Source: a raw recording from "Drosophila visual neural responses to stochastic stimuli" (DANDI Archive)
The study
The authors image neurons of the motion-detection circuit in the optic lobe of living Drosophila viewing visual stimuli. They alter ion channel expression in single cell types to ask how input timing sets the speed tuning of motion detection. Tm3 neurons are excitatory medulla inputs to T4, a direction-selective cell type for light edges.

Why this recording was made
It is one of many. This female is a control with no manipulation listed; other flies in the set carry RNAi against the channels slowpoke or cacophony in Tm3. The single panel shows Tm3 axons with GCaMP6f (brighter when calcium rises), excited at 930 nm. The clip is 59.69 s, 195 frames, about 0.31 s apart, each the average of 4 raw frames (6765-7544 of 11369), so faster changes are blurred. Times assume 13 Hz; the series header says 3 Hz, taken to be an error. Stored frames appear already motion-corrected, which can leave black margins and jumps. There is 1 px smoothing, fixed contrast, gamma 0.9 and 2x enlargement. The scale, orientation and stimulus during this clip are not recorded. Horizontal stripes or uniform flicker are probably stray stimulus light. The clip was not chosen for its content and may be uneventful.

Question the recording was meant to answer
Does calcium in control Tm3 axons change over time during a visual stimulus session, and if so where and how fast?

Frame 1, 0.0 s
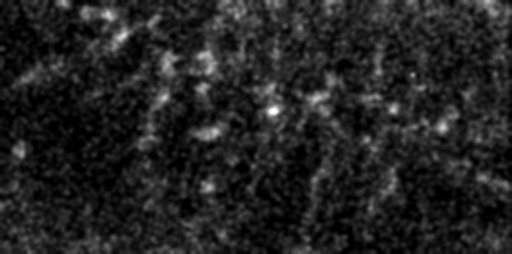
Tm3 neurons carry light-increment signals through the medulla, each pooling input from a few neighbouring columns [PMC4496578]. In earlier work, brightening hyperpolarises the lamina cell L1, which then releases less inhibitory glutamate, so Tm3 depolarises; GABAergic inhibition helps shape this ON response [PMC6845231]. Voltage-gated channels such as cacophony admit calcium at Tm3 terminals and drive acetylcholine release onto T4 dendrites in medulla layer 10, while the potassium channel slowpoke probably helps repolarise the membrane. T4 compares fast input from Tm3 and Mi1 with differently timed input from neighbouring columns, so the duration of Tm3's response should help set the speeds T4 prefers. This control fly shows that timing with no listed manipulation of the channels.

At the start, Tm3 calcium signal is low and uneven. A few compact swellings, probably presynaptic boutons, stand out in a loose band across the middle of the field, the brightest near its centre, and thin faint neurites run from or past some of them, as expected of axons linking synaptic layers. The brighter swellings may hold more calcium, but they could equally contain more GCaMP6f or lie better in focus; one frame cannot separate these. Without scale or orientation, I cannot assign layers or columns. A real response should make a bouton brighten and fade in place.

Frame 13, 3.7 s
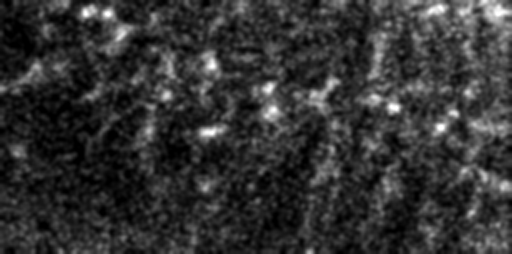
Tm3 axons have probably taken up calcium twice in quick succession, each time across much of the labelled arbor. At 2.2 s the upper of two central boutons and the beaded and branched processes toward one end of the band are brightest, and the signal is low again by 3.4 s. At 3.7 s the rise is strongest at the other end, where an isolated bouton doubles, a nearby pair and a long neurite brighten and diffuse signal doubles; the middle and opposite end rise in the same sample. Light increments covering many columns could do this, with the balance between ends reflecting which columns brightened more.

The lower central bouton, brightest at the start, barely changes at 3.7 s. Tissue lacking labelled axons brightens too, but by a small fraction of the rise in the boutons, so stray stimulus light probably accompanies the responses without explaining them. In another control fly filmed over the same recording frames, Tm3 axons also brighten near 2 to 2.5 s and at 3.7 s, as a shared stimulus would produce and tissue movement would not. The fade after 3.7 s is not yet seen.

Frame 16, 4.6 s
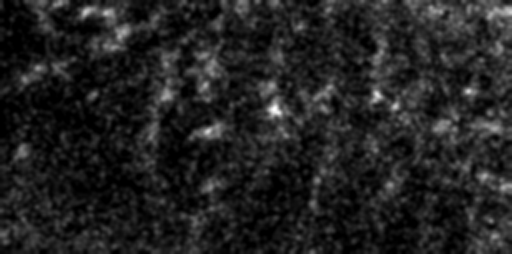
Tm3 axons are now losing calcium signal across the arbor, the fade back needed to support the 3.7 s rise as a response. The pair dims stepwise from 3.7 s and is a diffuse patch by 4.6 s, whereas the isolated bouton stays bright until about 4.3 s and then drops within one sample. The upper central bouton, the long neurite and the boutons toward the opposite end also lose about half their signal or fall toward their resting level. Tm3 terminals may therefore not recover in step, perhaps because their columns saw different light changes, though at 0.31 s sampling the lag rests on only a couple of frames.

As a Tm3 membrane repolarises, calcium channels close, and pumps and exchangers clear the calcium; slowpoke probably helps, but its current is not seen here. A decay of under a second also includes calcium unbinding from GCaMP6f.

The lower central bouton stays bright while the diffuse signal around the fading boutons falls, so uniform dimming cannot explain everything. A small focus shift still could contribute, since neighbouring neurites also change shape.

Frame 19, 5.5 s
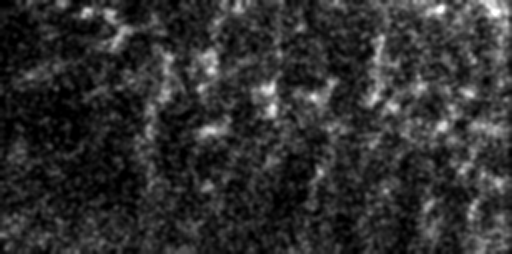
Tm3 axons have probably taken up calcium again, across much of the labelled arbor. Signal first ebbs: the lower central bouton dims by 4.9 s, and most of the band is low at 5.2 s. By 5.5 s, one sample later, boutons across the band and several long neurites brighten together. A light increment covering many columns could do this by depolarising many Tm3 cells at once, with calcium entering axon shafts as well as terminals; the stimulus itself is unknown.

The rise follows labelled processes, while the sparsely labelled tissue beyond the band changes little and a small isolated bouton there stays as it was. Added stray light alone fits this poorly, but a focus shift remains a rival, because whole neurites sharpen at once. Decay in place would favour calcium.

The lower central bouton dimmed and recovered within two samples, so it is not a fixed reference for its neighbours.

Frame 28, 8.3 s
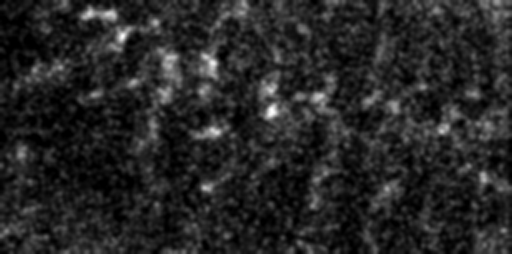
Tm3 terminals at one end of the band have probably gone through a longer calcium rise and fall, out of step with the rest of the arbor. There, the bouton beside the foot of a long neurite is already bright at 5.8 s, dips at 6.2 s, is bright again at 6.5 to 6.8 s and falls in place to near its resting level by 7.7 s. The neurite and most neighbouring boutons also fade after 6.8 s, though one briefly brightens at 8.0 s. Fewer open calcium channels and continued clearance would explain a decline of roughly 0.9 s. Input that lasts longer in those columns is one possible cause of the raised period of about 1.5 s.

Toward the other end, boutons and branched processes dim around 6.5 to 7.1 s and are bright again by 8.0 to 8.3 s, while the lower central bouton persists. The broad rise at 5.5 s therefore did not decay as one shared response. Columns seeing different light histories could behave this way, but so could a tilt of the focal plane, since diffuse signal falls with the fading boutons.

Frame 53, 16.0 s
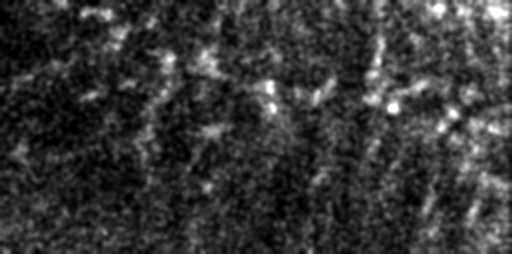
Tm3 axons have probably taken up calcium in the strongest rise so far, after two smaller rises had ended a quiet spell. The opposite end stays raised to about 9 s, and most of the arbor is low and flickering from about 10 to 13.5 s. At 14.2 s boutons and the long neurite brighten across the band for a single sample, and at 15.4 s the leading end, which responded earlier, brightens briefly again. By 16.0 s, one sample after a low, the bouton beside the foot of the long neurite more than doubles, as do the pair's upper member, the neurite and several finer processes, and the middle and opposite end brighten in the same sample. Depolarisation of many columns together would explain this, with calcium entering shafts as well as terminals.

Another control fly, filmed over the same recording frames, brightens in its Tm3 axons at 14 and 16 s as well, which favours a shared stimulus over movement. Diffuse signal also rises, mostly near labelled axons, and unlabelled tissue gains a little, so some stray stimulus light accompanies the response. The elongated bouton below the band blurs without clearly gaining signal, so focus is not perfectly still. The decay is not yet seen.

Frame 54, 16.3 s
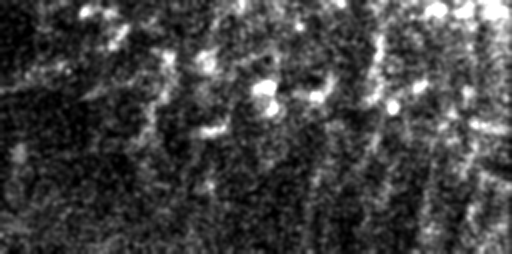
Tm3 axons across the band are still gaining calcium signal, and both ends and the middle reach or approach their peak together. The upper central bouton and the one just below it become much brighter, as do the bouton on the short branch beside them, the beaded and branched processes toward the opposite end, and the elongated bouton below the band. Most of these had already begun to rise at 16.0 s, in the same sample as the leading end, so the arbor shows one broad rise lasting two samples and no resolvable spread from end to end. A light increment over many columns would depolarise these Tm3 cells together.

At the leading end, the long neurite and foot bouton climb further, while the nearby pair already loses contrast against the rising diffuse signal, so those terminals are again not in step. The central bouton broadens sideways, which could be a slight focus change or a neighbouring process joining it. Tissue without labelled axons stays dark by comparison, arguing against uniform stray light as the main cause.

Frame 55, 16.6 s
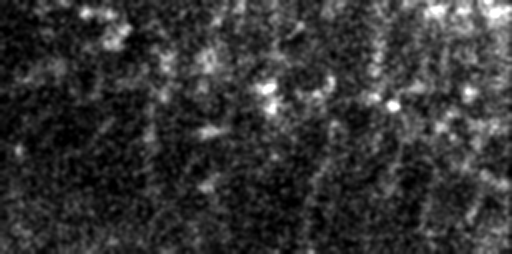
Tm3 axons have probably begun clearing calcium across much of the arbor, with no clear difference between shafts and terminals. Within one sample the long neurite at the leading end loses about two fifths of its signal and breaks into beads, and the beaded neurite toward the opposite end loses a similar share. Boutons on the side branch and the short branch fall as steeply, so their surface-to-volume ratio does not visibly set the rate. A fall this fast fits channels closing, calcium extrusion and unbinding from GCaMP6f, perhaps after a light increment that has already ended.

Other terminals hold on. The foot bouton, the farthest bouton and the two central boutons stay bright, although display saturation could hide a modest fall in the brightest. Those terminals may keep admitting calcium for longer or see longer input. The simultaneous loss in neurites at both ends also allows some focus change, probably mixed with real decay, and a little less stray light would make the drop look steeper only in the dimmest processes.

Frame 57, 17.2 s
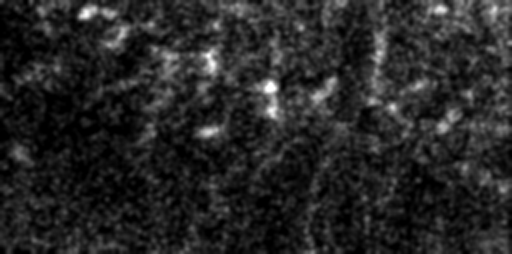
Tm3 axons are probably completing this calcium decline after a brief second rise in the middle and toward the opposite end. At 16.9 s the short-branch bouton, the beaded neurite and the upper central bouton return to about their 16.3 s level, while the foot bouton and the farthest bouton at the leading end are already falling. A second light increment that favoured those columns could do this, and the partial rebound of the long neurite would belong to it.

By 17.2 s the foot bouton drops sharply, the farthest bouton nears its resting level, and the short-branch bouton and beaded neurite lose two fifths or more of their signal. The pair is back near its resting level. The upper central bouton narrows but stays bright, and the bouton above the band also holds, so terminals again recover in different samples. Calcium clearance after channels close would fit these falls in place.

Toward the opposite end, one bouton sharpens as its neighbour fades, so focus shifts are probably mixed with decay. The drop in diffuse signal by 17.2 s includes less stray light, since unlabelled tissue darkens as well.

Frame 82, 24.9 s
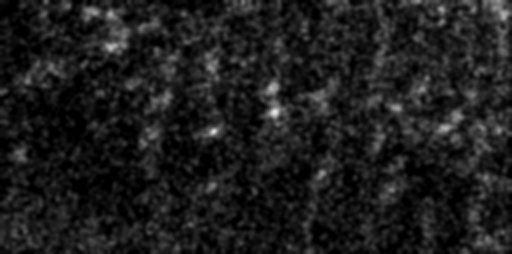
Tm3 axons have probably settled back to low, flickering calcium, interrupted by one modest rise. By 18.5 s the long neurite at the leading end is faint. At 23.4 s the foot bouton, the farthest bouton and the upper central bouton brighten together, the neurite follows partly by 23.7 s, and the central bouton is back near rest by 24.0 s. The foot bouton stays moderately raised to 24.6 s before weakening by 24.9 s. A small shared depolarisation could do this; it is well below the 16.0 s rise.

The upper central bouton, so bright at 16.3 s, has dropped by 18.5 s and is low for most of the interval, as is a bouton beyond it toward the opposite end. Calcium channels closing and pumps clearing the calcium would explain a fall over about a second followed by a lasting low.

The bouton just below becomes the brighter of the two for most of this time, matching its partner only at 23.4 s. It was also the brighter at rest, so its persistence probably reflects resting GCaMP6f content and focus, with no need for several seconds of calcium entry. Beaded processes toward the opposite end appear by 19.7 s and later blur, so small focus changes continue.

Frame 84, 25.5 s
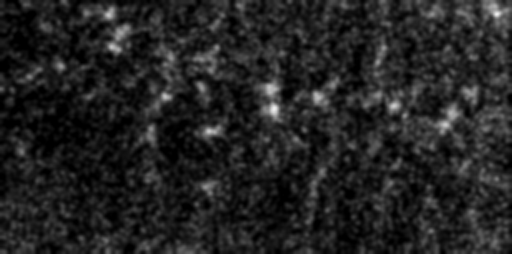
Tm3 terminals at the leading end may be taking up a little calcium, though the rise is much weaker than the one at 16.0 s. By 25.2 s the bouton beside the foot of the long neurite and one farther toward that end brighten in place, and both stay above their 24.9 s level at 25.5 s; the upper member of the pair rises with them and the lower one follows by 25.5 s. The foot bouton only regains the moderate level it had just before 24.9 s. In the middle, the upper central bouton recovers over the same two samples, nearing the one below it, and the short-branch bouton brightens mainly at 25.5 s. Mild depolarisation of several columns could admit calcium at these terminals, but differences of a single frame do not establish an order.

The long neurite stays broken and rises little, unlike at 16.0 s. Focus probably contributes: thin processes near the leading end appear at 25.2 s and mostly vanish by 25.5 s. With only two raised samples, this barely exceeds the ongoing flicker.

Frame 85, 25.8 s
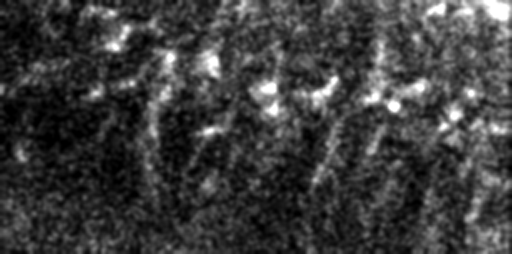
Tm3 axons across most of the band have probably taken up calcium abruptly, in a rise comparable in breadth to those at 5.5 and 16.0 s. Within one sample, the bouton beside the foot of the long neurite brightens strongly in place, as do the foot itself, a bouton on the side branch beside it and the pair farther toward the leading end. Toward the opposite end, a beaded neurite becomes nearly continuous and a bouton above the band more than doubles. Both central boutons rise, the upper one more. Depolarisation of many columns together could open calcium channels this widely; the weak rise at 25.2 s may have been its onset, but was no larger than the earlier flicker.

Another control fly, filmed over the same recording frames, also brightens in its Tm3 axons at 25.8 s, so a shared stimulus is the likeliest trigger. A focus change may be mixed in: the neurite below the middle gains its upper part while losing its lower part. A few small boutons barely change and unlabelled tissue gains little, so uniform light cannot explain the rise. Its decay is not yet seen.

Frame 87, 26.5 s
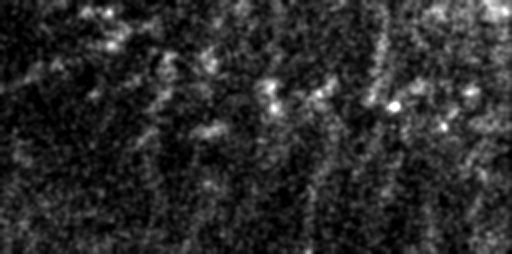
Tm3 axons have probably begun clearing calcium after the broad rise, which supplies the decay my last note lacked. Toward the opposite end, the beaded neurite breaks up by 26.2 s, and the boutons near it and above the band weaken in place by 26.5 s. The angled process in the middle splits into two beads and then fades, and the pair near the leading end shrinks to a small spot. Falls over 0.3 to 0.7 s fit channels closing, calcium extrusion and unbinding from GCaMP6f.

The bouton beside the foot of the long neurite stays bright, outlasting the pair as it did after 16.0 s. That terminal may admit calcium for longer, but more GCaMP6f and display saturation could give the same appearance.

The long neurite's shaft meanwhile becomes more continuous, and the elongated bouton below the band blurs and broadens, so focus is still shifting. Diffuse signal also falls widely, so reduced stray light may exaggerate the decay.

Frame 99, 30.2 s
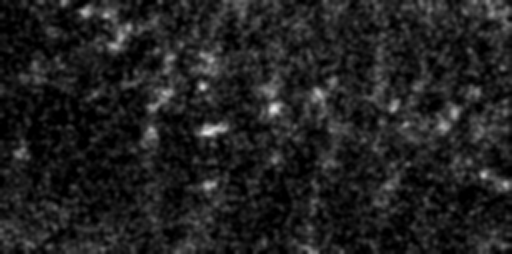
Tm3 terminals at the leading end have probably finished clearing the calcium from the 25.8 s rise. The bouton beside the foot of the long neurite stays bright to 27.1 s, is clearly dimmer by 27.4 to 27.7 s and weak by 28.3 s; the one farther toward that end fades over the same period, and the neurite loses most of its signal. Holding for over a second and then falling in place resembles the response after 16.0 s, as expected if calcium entry ends and extrusion takes over. The pair keeps a moderate signal, its two members trading brightness.

Toward the opposite end a second, smaller rise follows: the beaded neurite joins up again at 27.7 s as nearby boutons brighten, several stay raised to about 28.6 s, and they weaken by 30.2 s. Input reaching those columns about two seconds after the leading end could explain it. Meanwhile the elongated bouton below the band sharpens and brightens, so focus is probably still drifting.

Leading-end rises have so far gathered near 4 to 7, 14 to 17 and 23 to 27 s, roughly 10 s apart. A repeating stimulus could cause that, but three groups are few, and periodic tissue movement remains possible.

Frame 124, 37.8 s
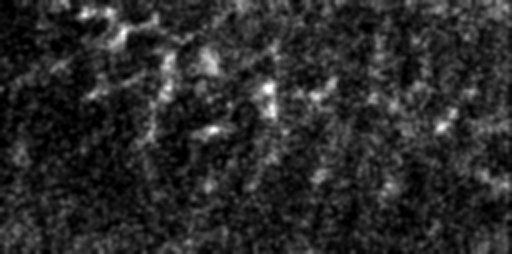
Tm3 axons at the leading end have probably gone through a run of modest calcium rises, followed by a sustained one in the middle and toward the opposite end. At 32.3 to 32.6 s the rise is broad: the foot bouton, long neurite, short branch, upper central bouton and a branched process toward the opposite end all brighten, and all are lower by 32.9 to 33.2 s. The farthest bouton brightens alone at 34.5 s, and between 35.7 and 36.6 s it rises again with the foot bouton and the long neurite. At 37.8 s the two central boutons, the beaded neurite, the bouton above the band and the branched processes strengthen, while the foot bouton and neurite have already faded. Columns seeing a light change in sequence could depolarise and admit calcium in this order.

A tilting focal plane is a rival, because thin oblique neurites come into view at the opposite end just as the leading end dims. Another control fly, filmed over the same recording frames, also brightens strongly at 32.3 to 32.6 s, so that rise at least is probably driven by the stimulus. The leading-end group, centred near 35 s, again falls about 10 s after the last.

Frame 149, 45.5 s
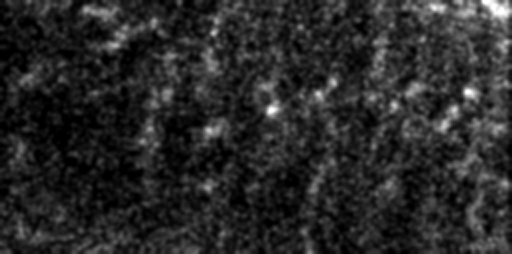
Tm3 axons toward the opposite end have probably cleared the calcium from the 37.8 s rise, and the leading end has since gone through two modest rises of its own. The beaded neurite and the bouton above the band dip at 39.1 s, recover at 39.4 to 40.0 s and are low by 40.3 s, so that end was raised for about two seconds. The upper central bouton fades more steadily and falls below the one beneath it by 39.4 s. Closing calcium channels and continuing extrusion would explain these falls, with longer or repeated input prolonging the raised period.

At the leading end, the foot bouton, long neurite and farthest bouton brighten weakly at 42.8 to 43.4 s and dim by 44.3 s. A second rise follows at 44.6 to 44.9 s in the long neurite, the side-branch bouton and both members of the pair, and at 45.5 s the farthest bouton is at its brightest of this interval. The middle and opposite end barely join. Light reaching only the leading columns could explain this, about 10 s after their previous group of rises.

Focus remains a rival, because a large bright structure at that edge brightens with these axons as the elongated bouton blurs.

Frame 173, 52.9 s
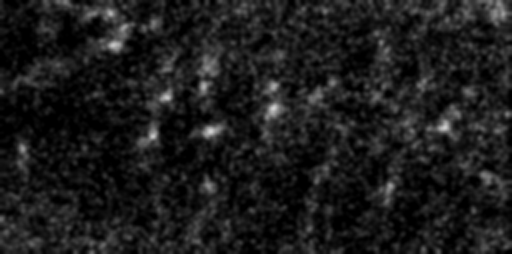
Tm3 axons in the middle and toward the opposite end have probably gone through another calcium rise and fall, after the leading end had begun to recover. There, the farthest bouton is clearly dimmer by 46.2 s and weak by 47.1 to 48.0 s, while the pair keeps a moderate, resting signal. Branched processes toward the opposite end then strengthen at 48.0 s and are brightest around 49.2 to 49.5 s, when the central boutons also peak. Most weaken by 50.8 to 51.7 s, apart from single-sample returns in the upper central bouton and one branched process, as expected once calcium entry ends and extrusion takes over.

The order repeats that at 36.6 to 37.8 s, and the peak comes about 11 s after 37.8 s, modestly supporting a repeated stimulus reaching columns in sequence. The lag between ends is longer this time, however, and a tilting focal plane could give the same order: the large structure at the leading edge fades as opposite-end processes appear.

The lower central bouton rises with its partner at 49.2 s, so its higher resting signal does not make it unresponsive. By 52.9 s a few boutons remain distinct against low diffuse signal, perhaps through sharper focus rather than new calcium entry.

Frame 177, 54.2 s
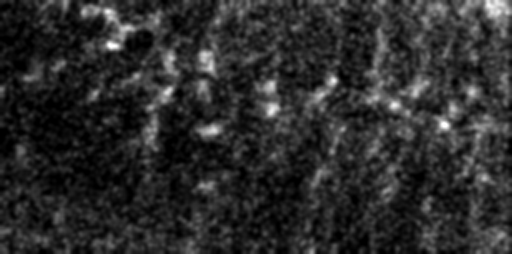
Tm3 axons across the band have probably begun another broad calcium rise. At the leading end, the bouton beside the foot of the long neurite emerges by 53.2 s, strengthens by 53.5 s and stays visible through a dip at 53.8 s. It is brighter at 54.2 s, along with the pair, the farthest bouton and a now continuous long neurite. Depolarisation of many columns could open calcium channels this widely, but the decay is not yet seen. This is about 10 s after the leading end's rises near 44 to 46 s, so the slow repeat there continues.

Branched processes toward the opposite end brighten over the same samples, and the beaded neurite nearly joins, though these gains are smaller. They come only 5 s after that end's 49.2 s peak, so columns do not always respond in sequence from the leading end, and its repeat is less regular.

The dip at 53.8 s dims diffuse signal too, so focus may add to the rise, and thin processes sharpen at both ends. Tissue without labelled axons and an isolated bouton beyond the opposite end change little, so uniform light cannot explain it. Another control fly, filmed over the same recording frames, also brightens near 54 s.

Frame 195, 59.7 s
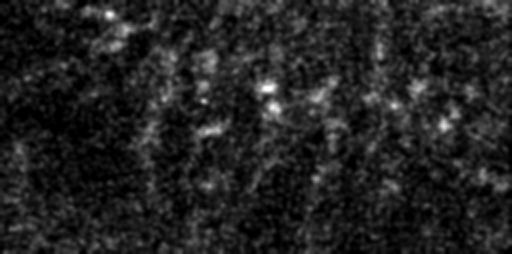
Tm3 axons have probably gone through a long calcium rise at the leading end, then a second rise shared by both ends that outlasts it in the middle and toward the opposite end. The foot bouton climbs from 55.4 s and is brightest at 56.0 to 56.3 s with the farthest bouton and long neurite, while the middle rises only modestly. All are lower at 56.6 to 57.2 s. At 57.5 s the long neurite, its foot, the central boutons and the beaded neurite brighten together within one sample. The leading end fades by 58.5 s, whereas the central bouton, the elongated bouton and the boutons above and toward the opposite end stay bright to about 59 s, and most are falling by 59.7 s, as expected when calcium entry ends and extrusion takes over.

The earlier onset at the leading end fits input reaching those columns first, but the 57.5 s onset is shared, so what differs most clearly there is how long each end stays raised. The elongated bouton gains a hooked tip, perhaps a neighbouring process now bright enough to see, or a focus change. Opposite-end peaks at 37.8, 49.2 and about 58 s are loosely periodic. Tm3 calcium responses are well supported, but their true speed remains blurred by averaging and GCaMP6f.

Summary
In earlier work, brightening relieves Tm3 of glutamatergic inhibition from the lamina cell L1 [PMC6845231]. Tm3 depolarises, calcium enters its terminals, and acetylcholine is released onto T4. In this control fly, GCaMP6f signal in the Tm3 axons rose repeatedly over a low, flickering level. Broad rises came at 2.2, 3.7, 5.5, 14.2, 16.0, 25.8, 32.3 and 57.5 s, the one at 16.0 to 16.3 s being the strongest overall. Others were confined more to one end: the leading end near 23, 36, 45 and 56 s, and the middle and opposite end near 28, 38 and 49 s. Terminals did not recover together: some lost half their rise within one sample, while others took over a second. Channel closure and calcium extrusion would explain the falls. Small focus shifts probably continued throughout, but the same processes were present, dimly, in the quiet frames.

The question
Yes, with limits. Calcium signal in control Tm3 axons changes over time, with two or more timescales: rises within one or two 0.31 s samples, falls to half in roughly 0.3 to 1.5 s, and at the leading end a grouping of rises about every 10 s. The speeds are limits set by averaging and GCaMP6f, not Tm3 kinetics. The changes are probably visual. Another control fly filmed over the same recording frames brightened at many of the same moments (correlation of whole-field signal 0.62 at zero lag, against at most 0.30 when shifted in time), and a third agreed over the 5 s that overlap. Movement would not be shared between flies. Part of the shared signal is stray stimulus light, because unlabelled tissue brightens too, but by far less than the axons, whose contrast against their surroundings also follows the shared pattern, though more weakly. The stimulus itself is not recorded, so the light change behind each rise is unknown, and channel effects cannot be judged from control flies alone.

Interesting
The leading end repeats about every 10 s (autocorrelation 0.56 at 10 s and 0.51 at 20 s), while the stray light shows little such repeat. A slow pattern that moves or changes locally, on top of brief wide brightening, could do this; confidence is moderate, as one minute holds only six repeats. Aligning the stimulus record would test it.

The opposite end's 10 s component lags the leading end by about 2 s, although the brief broad rises are simultaneous. This could reflect input sweeping across columns; confidence is low to moderate, since the lag varies from event to event and a tilting plane is not excluded. Receptive-field mapping and reversing the stimulus direction should reverse the order.

Two adjacent central boutons differ: the lower has the higher resting signal and changes less, while the upper rises steeply and overtakes it at events such as 16.3 and 59.7 s. They could belong to different cells, or to one axon with more GCaMP6f or resting calcium in one terminal; confidence is moderate for the difference and low for its cause. A calcium-insensitive marker and single-cell labelling would test it.

The foot bouton outlasted the nearby pair after 16.0 and 25.8 s. Terminals may differ in calcium entry or clearance; confidence is low, given display saturation. Repeated identical flashes, imaged faster, would show whether the difference is consistent.

